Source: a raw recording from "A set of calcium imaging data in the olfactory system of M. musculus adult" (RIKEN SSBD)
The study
In vivo two-photon GCaMP imaging of the adult mouse olfactory system, from sensory neurons to mitral/tufted cells, comparing activity during nasal airflow and during odors at several dilutions.

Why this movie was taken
It is one of many odor recordings, not chosen for what it shows. The mouse is tracheotomized, with artificial sniffing (inferred, one cycle per 0.6 s). GCaMP3 reports calcium in olfactory bulb mitral/tufted cells (dendrites in glomeruli, inferred). Odor: propionaldehyde 1:1000 (dilution inferred from the file name). Stimulus times are not recorded; onset at about 55 s is inferred from signal timing in sampled trials of this series, and the offset is unknown. Both panels show the same 509 x 509 µm field. Left: fluorescence, fixed contrast. Right: dF/F against the 48-53 s mean; black no change, red to yellow to white increase, blue to cyan decrease. 88 frames, 0.429 s apart (3-frame running mean), from 39.9 to 77.3 s of an 81 s recording. No motion or bleaching correction; single sniffs cannot be resolved and flicker or banding may be aliasing.

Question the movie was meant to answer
Does mitral/tufted cell calcium change around the odor period, and if so where, when and in which direction?

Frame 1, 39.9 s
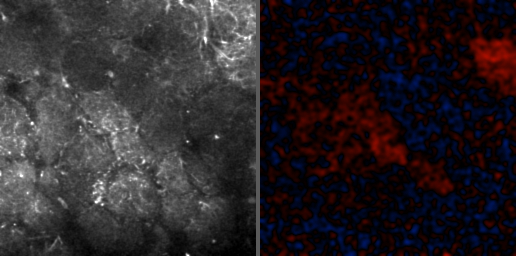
The glomerular layer of the olfactory bulb is where sensory axons expressing one odorant receptor converge and excite the apical dendritic tufts of a private set of mitral and tufted cells. These output neurons carry the GCaMP3, so the rounded, closely packed territories are probably glomeruli filled with their tufts, and the bright fibres in one corner are probably thicker dendrites. Unlabelled sensory axons and local interneurons should also be present; in other work, periglomerular, short-axon and granule cells restrain mitral/tufted firing, so an odor can lower calcium as well as raise it. Artificial sniffing moves air over the epithelium, which can itself drive sensory neurons. Propionaldehyde will test which glomerular channels change on top of that drive.

The inferred odor onset is still about 15 s away, yet the output neurons are not uniformly at rest. Calcium is modestly higher than in the later reference window in a corner territory and in a band of adjoining central glomeruli, and slightly lower in the territory beside that band. Edges that partly follow glomerular territories suggest spontaneous or airflow-driven fluctuation, although slow drift or bleaching could contribute. This is not an odor response.

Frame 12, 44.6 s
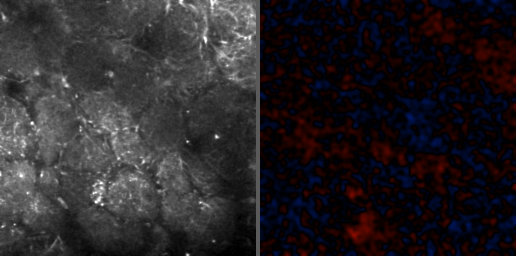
Before the odor, mitral/tufted calcium is fluctuating in individual glomeruli rather than holding a steady level. The raised calcium in the corner territory and the central band mostly subsides within about a second. The small glomerulus beside the round, brightly speckled one then stands out at 40.8 s, about 9% above reference, and fades. By 44.6 s a dim glomerulus next to the bright puncta has risen by a similar amount, and the corner is weakly up again. The territory beside the central band stays about 3-6% below its later reference level, with shifting edges.

Falls this fast, followed by rises elsewhere, weaken bleaching or slow drift as the main explanation. Because tufts within one glomerulus share sensory input and are coupled in other work, their calcium would probably rise and fall together, driven by spontaneous input or airflow. Sniff cycles aliased by the frame rate could produce some of this waxing and waning. A later odor response must exceed these small, transient changes.

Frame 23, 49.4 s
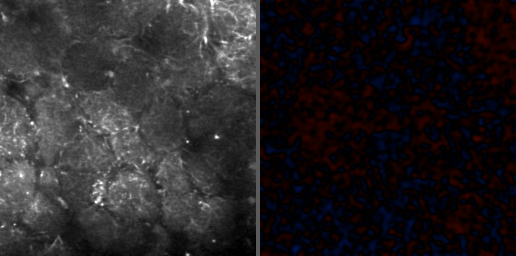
Mitral/tufted cells are still in the pre-odor state, and their small calcium fluctuations continue to move among glomeruli. The dim glomerulus beside the bright puncta loses its rise by 46.3 s. Two adjoining territories beyond the round, brightly speckled glomerulus, already faintly raised at 44.6 s, are then at their clearest, and they fade by about 47.6 s. The below-reference patch near the central band widens at 45.5 s and is mostly gone within a second, so that territory is not held persistently low.

Brief, local changes of both signs suggest fluctuating sensory or network drive, with local inhibition perhaps contributing to the dips, although aliased sniffing remains possible. By 49.4 s only a faint rise remains in the corner and left of centre. This calm does not show that the circuit has fallen silent: from 48 s the frames lie within the reference window, so deviations are partly small by construction.

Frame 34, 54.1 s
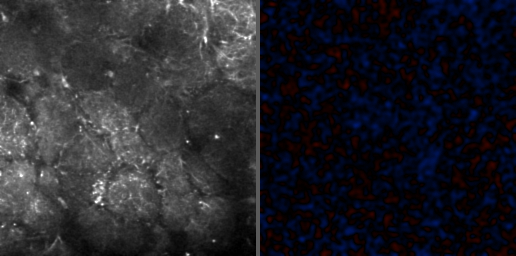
Mitral/tufted cells show no odor response yet, and individual glomeruli keep fluctuating on their own up to the inferred onset. The clearest case is the small glomerulus beside the round, speckled one. Its calcium is below the reference mean at 50.2 s, above it at 52.4 s, partly faded by 53.2 s and weakly below again at 54.1 s, while its neighbours change little. A swing confined to one territory suggests its tufts share a waxing and waning drive, probably spontaneous or airflow-evoked sensory input shaped by local inhibition. Aliased sniffing cannot be excluded. Because the reference window includes most of this swing, the low phase may be only the trough of ongoing activity rather than active suppression.

The corner dendrites, faintly raised at 49.4 s, slip slightly below reference by 52.4–53.2 s, and by 54.1 s a weak decrease extends patchily toward the centre. This is too faint and too early to call odor inhibition; declining background drive or slight focal drift would also fit.

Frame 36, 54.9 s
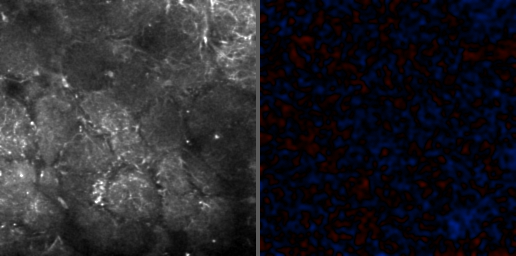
Most mitral/tufted cells remain in their fluctuating pre-odor state, but at the inferred onset one glomerulus shows a candidate first change, and it is a decrease. In the territory with the short bright fibre, beyond the round speckled glomerulus, calcium shows no coherent dip at 54.5 s but lies below reference by 54.9 s in a compact patch, while its neighbours stay mixed. If real, its output neurons have probably lost some airflow-evoked excitation or come under local interneuron inhibition. It is as weak as earlier spontaneous dips, so only persistence would link it to propionaldehyde; the running mean also blurs its exact start.

The weak decrease toward the centre is broadest at 54.5 s and thins by 54.9 s, more like ongoing fluctuation than sustained suppression. A faint rise crosses the lower corner dendrites as a straight horizontal strip, suggesting brief motion or sniff aliasing rather than glomerular activation. No glomerulus is clearly excited yet.

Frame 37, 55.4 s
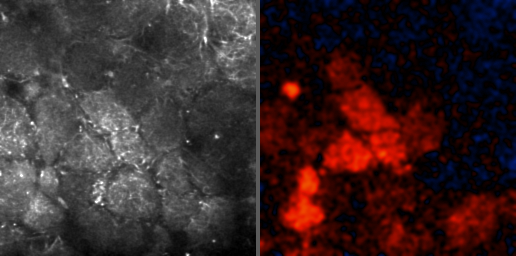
Mitral/tufted cells now respond to what is very probably propionaldehyde: within one frame step, calcium rises together in a subset of glomeruli. The strongest rises fill the three central glomeruli, the small glomerulus beside the bright puncta with the territory below it, and a compact spot roughly 30 µm across, either a small glomerulus or a cell body. Fluorescence itself brightens there, well beyond any earlier fluctuation.

Sensory axons whose receptors bind the odor probably release glutamate onto these tufts, opening glutamate receptors and voltage-gated calcium channels. Dark seams separate the central glomeruli, as expected of parallel channels with private input. The round speckled glomerulus barely changes despite active neighbours, so this is not a general rise in excitability. The corner dendrites stay slightly below reference, no more than before.

The territory with the short bright fibre now rises, so its dip at 54.9 s was not lasting odor suppression. The running mean hides any order of recruitment among glomeruli.

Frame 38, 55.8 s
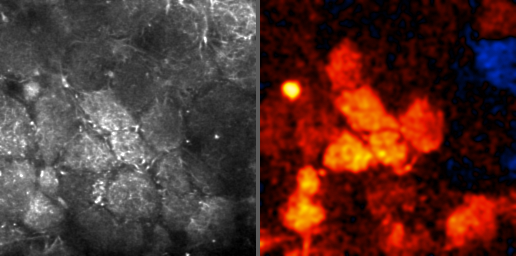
Mitral/tufted cells in the responding glomeruli are still gaining calcium, and the odor response now includes a decrease. The three central glomeruli climb to about 60-70% above reference and the small compact spot further still. The dim glomerulus beside the central band, barely raised at 55.4 s, now fills to its borders, as does the one at the band's far end. Later filling could mean weaker or slower sensory drive, but GCaMP3 kinetics and the running mean stretch the rise, and line-by-line scanning probably accounts for much of the far-end lag. The round speckled glomerulus rises by less than a fifth, little more than the dim tissue beside it, so diffuse out-of-focus signal may explain that.

The corner dendrites resolve into two territories of opposite sign. The outermost rises weakly, while the adjoining one falls about 16% in a compact patch deeper than its earlier drift. That sharp border argues against defocus or bleaching. Odor-recruited periglomerular or short-axon cells may be inhibiting these tufts, or their airflow-driven sensory input may have dropped. Calcium alone cannot distinguish these, although in other mouse work suppressed mitral/tufted calcium nearly always accompanied reduced glutamate release onto the tufts [PMC8059884], which favours lost drive.

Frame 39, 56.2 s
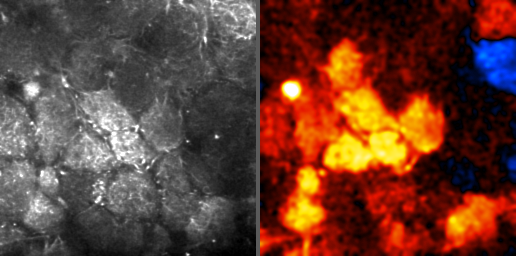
Propionaldehyde is still driving mitral/tufted calcium up, and a second, weaker group of glomeruli is joining the first. The elongated glomerulus beside the central band, only patchily raised at 55.8 s, now fills much of its outline at about half above reference, and its speckled outer neighbour is up by about a third. Their sensory axons probably carry receptors with lower affinity for this odor, giving smaller and slower drive. Spillover of excitation is less likely, because the seams around the central glomeruli remain and the round speckled glomerulus, up by about a quarter, hardly exceeds the diffuse rise of the tissue beside it.

The dim glomerulus and the one at the band's far end climb further, narrowing their gap with the three central glomeruli. The compact spot reaches the top of the display range, so any further rise there would be hidden.

In the corner, the decrease deepens to about 30% within the same borders while the outermost territory rises as much. Growth alongside the excitation strengthens the case for odor-linked suppression, from local inhibition or lost airflow-evoked input.

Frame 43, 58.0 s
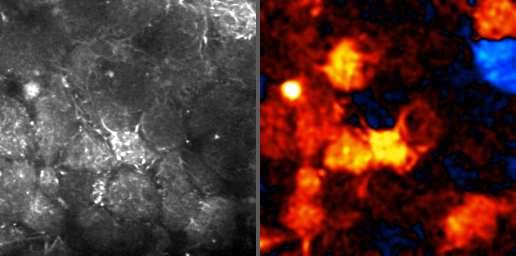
Mitral/tufted output is diverging among the excited glomeruli: some responses collapse while others are sustained. The uppermost of the three central glomeruli is already falling by 56.7 s and slips to just below reference by 58.0 s. The dim glomerulus peaks at 56.7 s near 90% and keeps less than a fifth of that rise. The brightest central glomerulus stays about 100% raised between them, and the far-end glomerulus also persists, while the third central one loses about a third. A dim territory beyond the round speckled glomerulus is briefer still, about 50% up at 56.7 s and back at baseline within a second. Unequal decay argues against defocus or a simple shared end of stimulus. Receptor adaptation or strong feedback and lateral inhibition probably cuts the drive selectively, though odor offset with different clearance remains possible. The undershoot is as weak as pre-odor dips, so active inhibition is unproven.

As the neighbours fade, active fibres remain along their borders, some joining the bright glomerulus; these are probably its cells' dendrites, previously masked. The corner suppression holds near 39% and the outermost territory levels off just below 50%, so opposite-signed responses outlast the transient ones.

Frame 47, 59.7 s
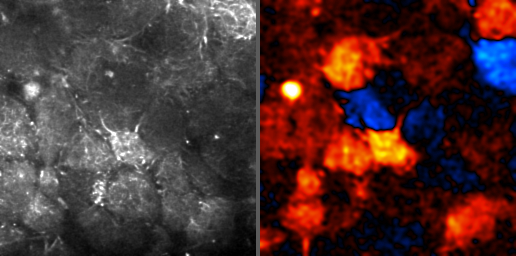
Mitral/tufted cells in two glomeruli that propionaldehyde first excited now fall below their pre-odor calcium level, giving a biphasic response. The uppermost central glomerulus deepens steadily from 58.0 s and then levels off after about 59.2 s. The dim glomerulus follows: its centre crosses below reference at 58.4 s, and the decrease fills most of its outline by 59.7 s. The depth and persistence of the first undershoot now exceed the pre-odor dips, so my caution that it was no stronger than them no longer holds.

Simple decay of the odor response should stop near baseline. Feedback or lateral inhibition, calcium-activated potassium currents, or adapted sensory neurons that no longer respond to airflow could each carry calcium lower. The brightest glomerulus between them declines only slowly, as does the active glomerulus beyond the uppermost, so the suppression is selective.

The fibre joining the brightest glomerulus stays active while the rest of the dim glomerulus's rim fades, supporting its assignment to the brightest glomerulus, but not that of the whole rim. The opposed corner territories hold.

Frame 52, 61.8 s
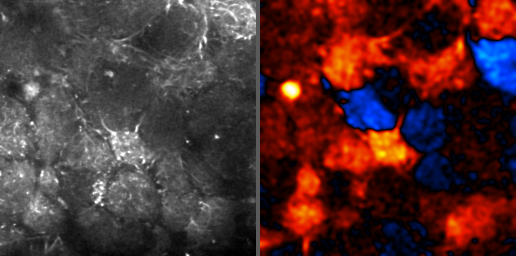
Mitral/tufted output is still being reshaped about five seconds after the inferred onset, as two more channels become active while early responders slowly decline. The fibrous territory beside the suppressed corner and a glomerulus at the far edge of the field, beyond the active one bordering the uppermost central glomerulus, both climb steadily from about 10% to about 35% above reference. A thick process at the fibrous territory's edge, probably a dendrite of its own cells, brightens with it. A ramp over two seconds outlasts what GCaMP3's kinetics and the running mean would add to a sharp onset. Accumulating odor at low-affinity receptors or release from inhibition could explain it; in other mouse work, weakly driven glomeruli can receive glutamate input that builds over repeated sniffs [PMC8059884]. An odor-off response is less likely, because the early responders show no shared abrupt fall.

Suppression remains confined. The two biphasic glomeruli stay low and deepen slightly, whereas a weak 5-6% decrease in the small glomerulus beside the round speckled one is no larger than its own pre-odor swings. The brightest central glomerulus and the compact spot ease gradually, so excitation is prolonged rather than switched off.

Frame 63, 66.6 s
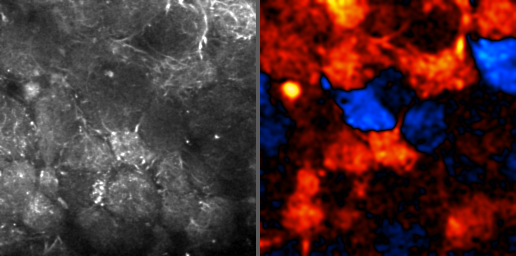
Mitral/tufted cells in the far-edge glomerulus continue their slow ramp and overtake the fibrous territory. Their calcium rises from about 35% at 61.8 s to about 67% at 63.5 s and plateaus near 85% from 65 s, with fluorescence brightening too. Its neighbour on the side away from the fibrous territory follows more weakly, from 12% to about 27%, while the fibrous territory and its thick process plateau. Slow ramps of different size in adjoining channels suggest weak sensory drive that builds with repeated sniffs, or gradual disinhibition. An odor-off response remains possible, but no collapse shared across glomeruli marks an offset.

The brightest central glomerulus and the compact spot keep easing. The suppressed corner and both biphasic glomeruli hold their low calcium, as expected of lasting inhibition or lost airflow drive.

The speckled territory below the compact spot, about 30% up early in the response, has declined steadily and crosses below reference near 65.2 s, ending about 6% low. It may be entering the same biphasic course more slowly, although this decrease is still within the range of pre-odor dips. The small glomerulus beside the round speckled one returns above reference by 62.7 s and keeps fluctuating.

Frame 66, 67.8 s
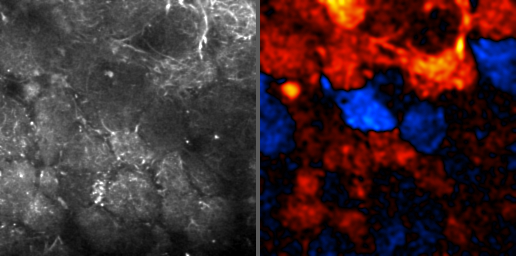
Odor drive to mitral/tufted cells is probably ending. Calcium, which had been easing slowly, now falls together in several separated glomeruli. The brightest central glomerulus, its third central neighbour, the small glomerulus near the bright puncta with the territory below it, and a territory beyond the round speckled glomerulus all weaken clearly by 67.4 s and more by 67.8 s; the compact spot drops mainly in the last step. Loss of sensory glutamate release as propionaldehyde clears would explain this shared timing. If so, the early collapses and late recruitments probably happened with odor still present, which weakens the odor-off explanation for them.

The fibrous territory instead jumps from about 41% to 53%, arguing against a focus change; disinhibition or an off-response might drive this extra rise. The late edge glomerulus stays active. Corner suppression is also lifting, from 33% to 18% below reference, mostly in the last step and so in time with the falling excitation. Both biphasic glomeruli remain low, and the decrease below the compact spot strengthens and fills its territory. Adaptation, inhibition or weakened airflow drive may therefore outlast excitation in these channels but not in the corner.

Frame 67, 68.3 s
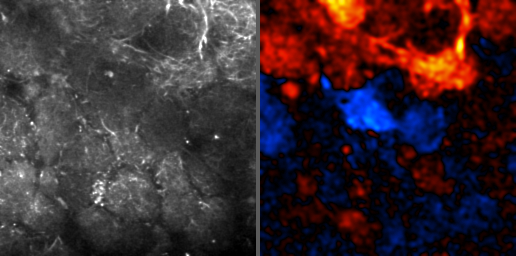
Mitral/tufted cells in the suppressed corner are back at their pre-odor calcium level, completing in about a second a recovery that began as excitation fell, with only thin traces of the decrease left. The raised outermost territory beside them fades sharply. Losing responses of both signs together, as the brightest and third central glomeruli also drop to slightly below baseline and the compact spot dims, strengthens the case that propionaldehyde drive has ended. The running mean stretches these changes, so the underlying switch may be faster still. The corner was probably held down by odor-dependent inhibition or reduced airflow drive that lifts as odor clears.

The adjoining fibrous territory and its thick process stay strongly active, so their activity alone does not hold the corner down. The late edge glomerulus also persists, perhaps through slow odor clearance or an off-response. Both biphasic glomeruli and the territory below the compact spot remain low, pointing to a slower process there, such as sensory adaptation or lingering inhibition. With the strong responders gone, a weak 15% rise in the dim glomerulus beside the bright puncta, carried through most of the odor response, now stands out.

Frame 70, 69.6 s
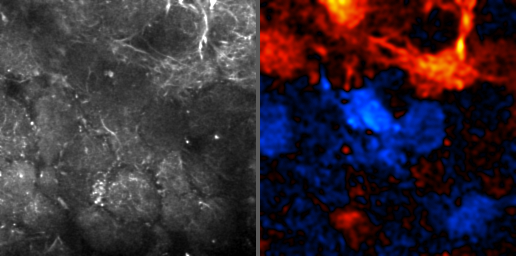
Mitral/tufted cells keep resetting as odor drive is probably lost, and some overshoot their pre-odor level in the opposite direction. In the formerly suppressed corner territory, calcium becomes weakly raised by 68.7 s and stays so through 69.6 s, along with a thin fibre at its edge. The recovery therefore goes beyond baseline. Released output neurons may rebound through intrinsic currents or disinhibition, or airflow drive may return. Meanwhile the outermost territory loses its remaining rise, so the two have reversed their relationship.

The territory with the short bright fibre gathers a compact decrease from 68.7 s that persists and deepens slightly, and the tissue between and below the two biphasic glomeruli, probably including the once-brightest one, also falls below reference. The compact spot's excitation is gone. Late undershoots in previously excited channels fit adapted sensory neurons responding less to airflow, or lingering feedback inhibition. The fibrous territory and the late edge glomerulus ease only slightly, so their drive outlasts the common fall.

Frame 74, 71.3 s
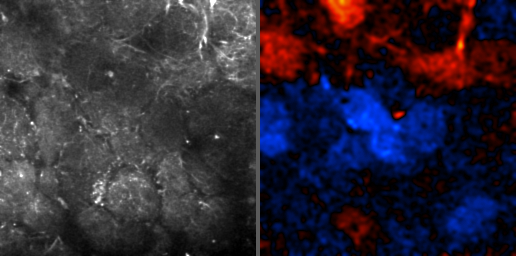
Mitral/tufted cells in the late-active channels are now losing their drive. Calcium in the fibrous territory falls from about 52% above reference at 69.6 s to 21% at 71.3 s, its thick process falling more slowly. The late edge glomerulus drops from 76% to 54%, and the neighbour on its far side eases only slightly. A gradual decline fits slow odor clearance or a fading off-response or disinhibition.

The undershoot is also redistributing. The uppermost central glomerulus, the deepest at about 34% below reference, begins to recover, whereas the once-brightest central one keeps falling until the two match near 26% by 71.3 s. The speckled territory below the compact spot stays low, and the outermost corner territory dips weakly below reference. Channels excited longest therefore seem to enter their low phase later, as activity-dependent adaptation or feedback inhibition would predict, though calcium cannot separate these.

A curved fibre arising from the once-brightest glomerulus, active since the odor response, dims over the same second. It is probably one of that glomerulus's dendrites losing calcium after its tuft; the steady structure of the round speckled glomerulus and bright puncta argues against a focal shift.

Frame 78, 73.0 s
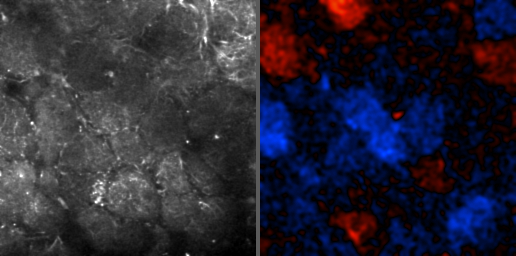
Mitral/tufted cells in the fibrous territory have now nearly finished their late response. Their calcium declines steadily and is close to reference by 73.0 s, and the thick process, which had lagged, fades with it, supporting its assignment to the same cells. The late edge glomerulus falls more slowly, from 54% to 38% above reference, and the neighbour on its far side from 27% to 20%, so no single clearance time fits all late channels; lingering odor at high-affinity receptors or lasting disinhibition may sustain them.

The formerly suppressed corner territory keeps its rise, with a dip at 72.6 s, while the outermost one sinks further below reference. Their reversed relationship therefore outlasts the fibrous territory's activity and does not seem to depend on it.

The uppermost central glomerulus regains about a third of its deficit and the once-brightest one rather less, as expected if adaptation or lingering inhibition wears off over seconds. The decreases in the speckled territory and the one with the short bright fibre persist. A weak 7% rise returns to the small glomerulus beside the round speckled one, which fluctuated by as much before the odor.

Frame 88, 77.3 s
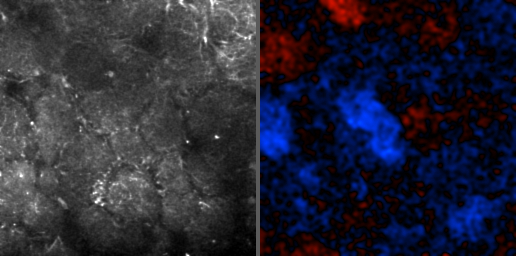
Mitral/tufted cells are partly back to fluctuating, but some channels still carry the after-effects of propionaldehyde. The small glomerulus beside the round speckled one peaks about 15% above reference near 73.9 s, is back at baseline by 74.7 s, returns weakly at 76.0-76.4 s and dips again. That waxing and waning resembles its own pre-odor activity. The dim glomerulus beside the bright puncta, weakly raised through most of the odor response, loses its rise between 73.9 and 75.2 s. The dark territory flanking the once-brightest central glomerulus, the dim biphasic one, climbs from 14% below reference to weakly above it by 76.4 s, so its low phase has ended.

By contrast, the once-brightest and uppermost central glomeruli stop recovering and stay about 20% low, as does the speckled territory below the compact spot. Persistent sensory adaptation or inhibition could hold them there; the nearly unchanged round speckled glomerulus argues against bleaching or drift as the cause.

The formerly suppressed corner territory settles close to baseline by 77.3 s, while the outermost one remains 7-9% low. The late edge glomerulus and the neighbour on its far side lose about a third of their rise and then hold steady, so recovery remains specific to each channel.

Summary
Sensory axons carrying one receptor type drive the mitral/tufted tufts of one glomerulus, and bulbar interneurons probably adjust that drive. From 39.9 to 54.9 s, GCaMP3 reported only weak calcium fluctuations of both signs, probably spontaneous or airflow-driven. At 55.4 s a subset of glomeruli rose together, and by 55.8 s one corner territory was falling beside a rising one. Responses then diverged. The uppermost central glomerulus and a dim one lost nearly all their excitation by 58.0 s and were below baseline by 59.7 s, while the brightest central glomerulus stayed active for about 12 s. A fibrous territory and an edge glomerulus began slow ramps together near 59.6 s and were strong by 64.8 s. Between 67.4 and 68.7 s several separated channels lost excitation and the corner lost its suppression, probably because odor drive ended. By 77.3 s some central glomeruli and a speckled territory remained about 20% low, while the edge glomerulus was still raised. Propionaldehyde thus evoked a changing pattern across channels rather than a uniform rise.

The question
Yes: mitral/tufted calcium changes around the inferred odor period, in both directions. Increases begin at 55.4 s in central glomeruli and the compact spot. A localized decrease in the corner is clear from 55.8 s, and central undershoots are clear by 59.7 s. By 68.3 s most early excitation has gone and the slowly recruited channels, which lie near one another, dominate. Coherent territories with sharp borders and opposite signs, and a nearly stationary field, argue against bleaching, drift or defocus.

The movie answers where and in which direction clearly, but timing only partly. Stimulus times are unrecorded and the running mean blurs onsets. A second propionaldehyde trial in the same field repeats the map of rises and falls closely from 55.8 to 71 s (spatial correlation about 0.9) but not the pre-odor fluctuations. The pattern is therefore locked to the stimulus; without a blank, a response to the airflow switch itself is unlikely but not excluded.

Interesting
1. The corner territory raised at 39.9 s is the one later suppressed, but the match elsewhere is partial: the central band overlaps only some later low territories, two others were not raised, and in the second trial the early rise mainly lay elsewhere. Suppression may show most readily in channels with ongoing airflow drive. Confidence: low. Test: pause airflow, compare blank trials, and image sensory axon terminals.

2. Corner suppression lifts and reverses, from 28% below to 15% above reference, between 67.4 and 68.7 s, close to the limit set by the running mean, whereas central undershoots last many seconds. The second trial shows the same contrast. Two mechanisms may be involved. Fast inhibition or withdrawn sensory drive could act in the corner; in other mouse work suppressed mitral/tufted calcium nearly always accompanied reduced glutamate input [PMC8059884]. Slow sensory adaptation could act centrally. Confidence: high for the difference, low for the mechanisms. Test: image glutamate and calcium together, block GABA receptors locally and vary odor duration.

3. The fibrous territory and edge glomerulus start about 4 s after the first responders and build over about 5 s or more, and the edge one outlasts them. Low-affinity receptors, glutamate input that facilitates over sniffs, slow odor accumulation or disinhibition could explain this. The late start recurs in the second trial, but there the edge glomerulus returns to baseline and its neighbour persists instead. Confidence: high for lateness, low for cause. Test: record odor concentration, vary the dilution, and image sensory input alongside output.

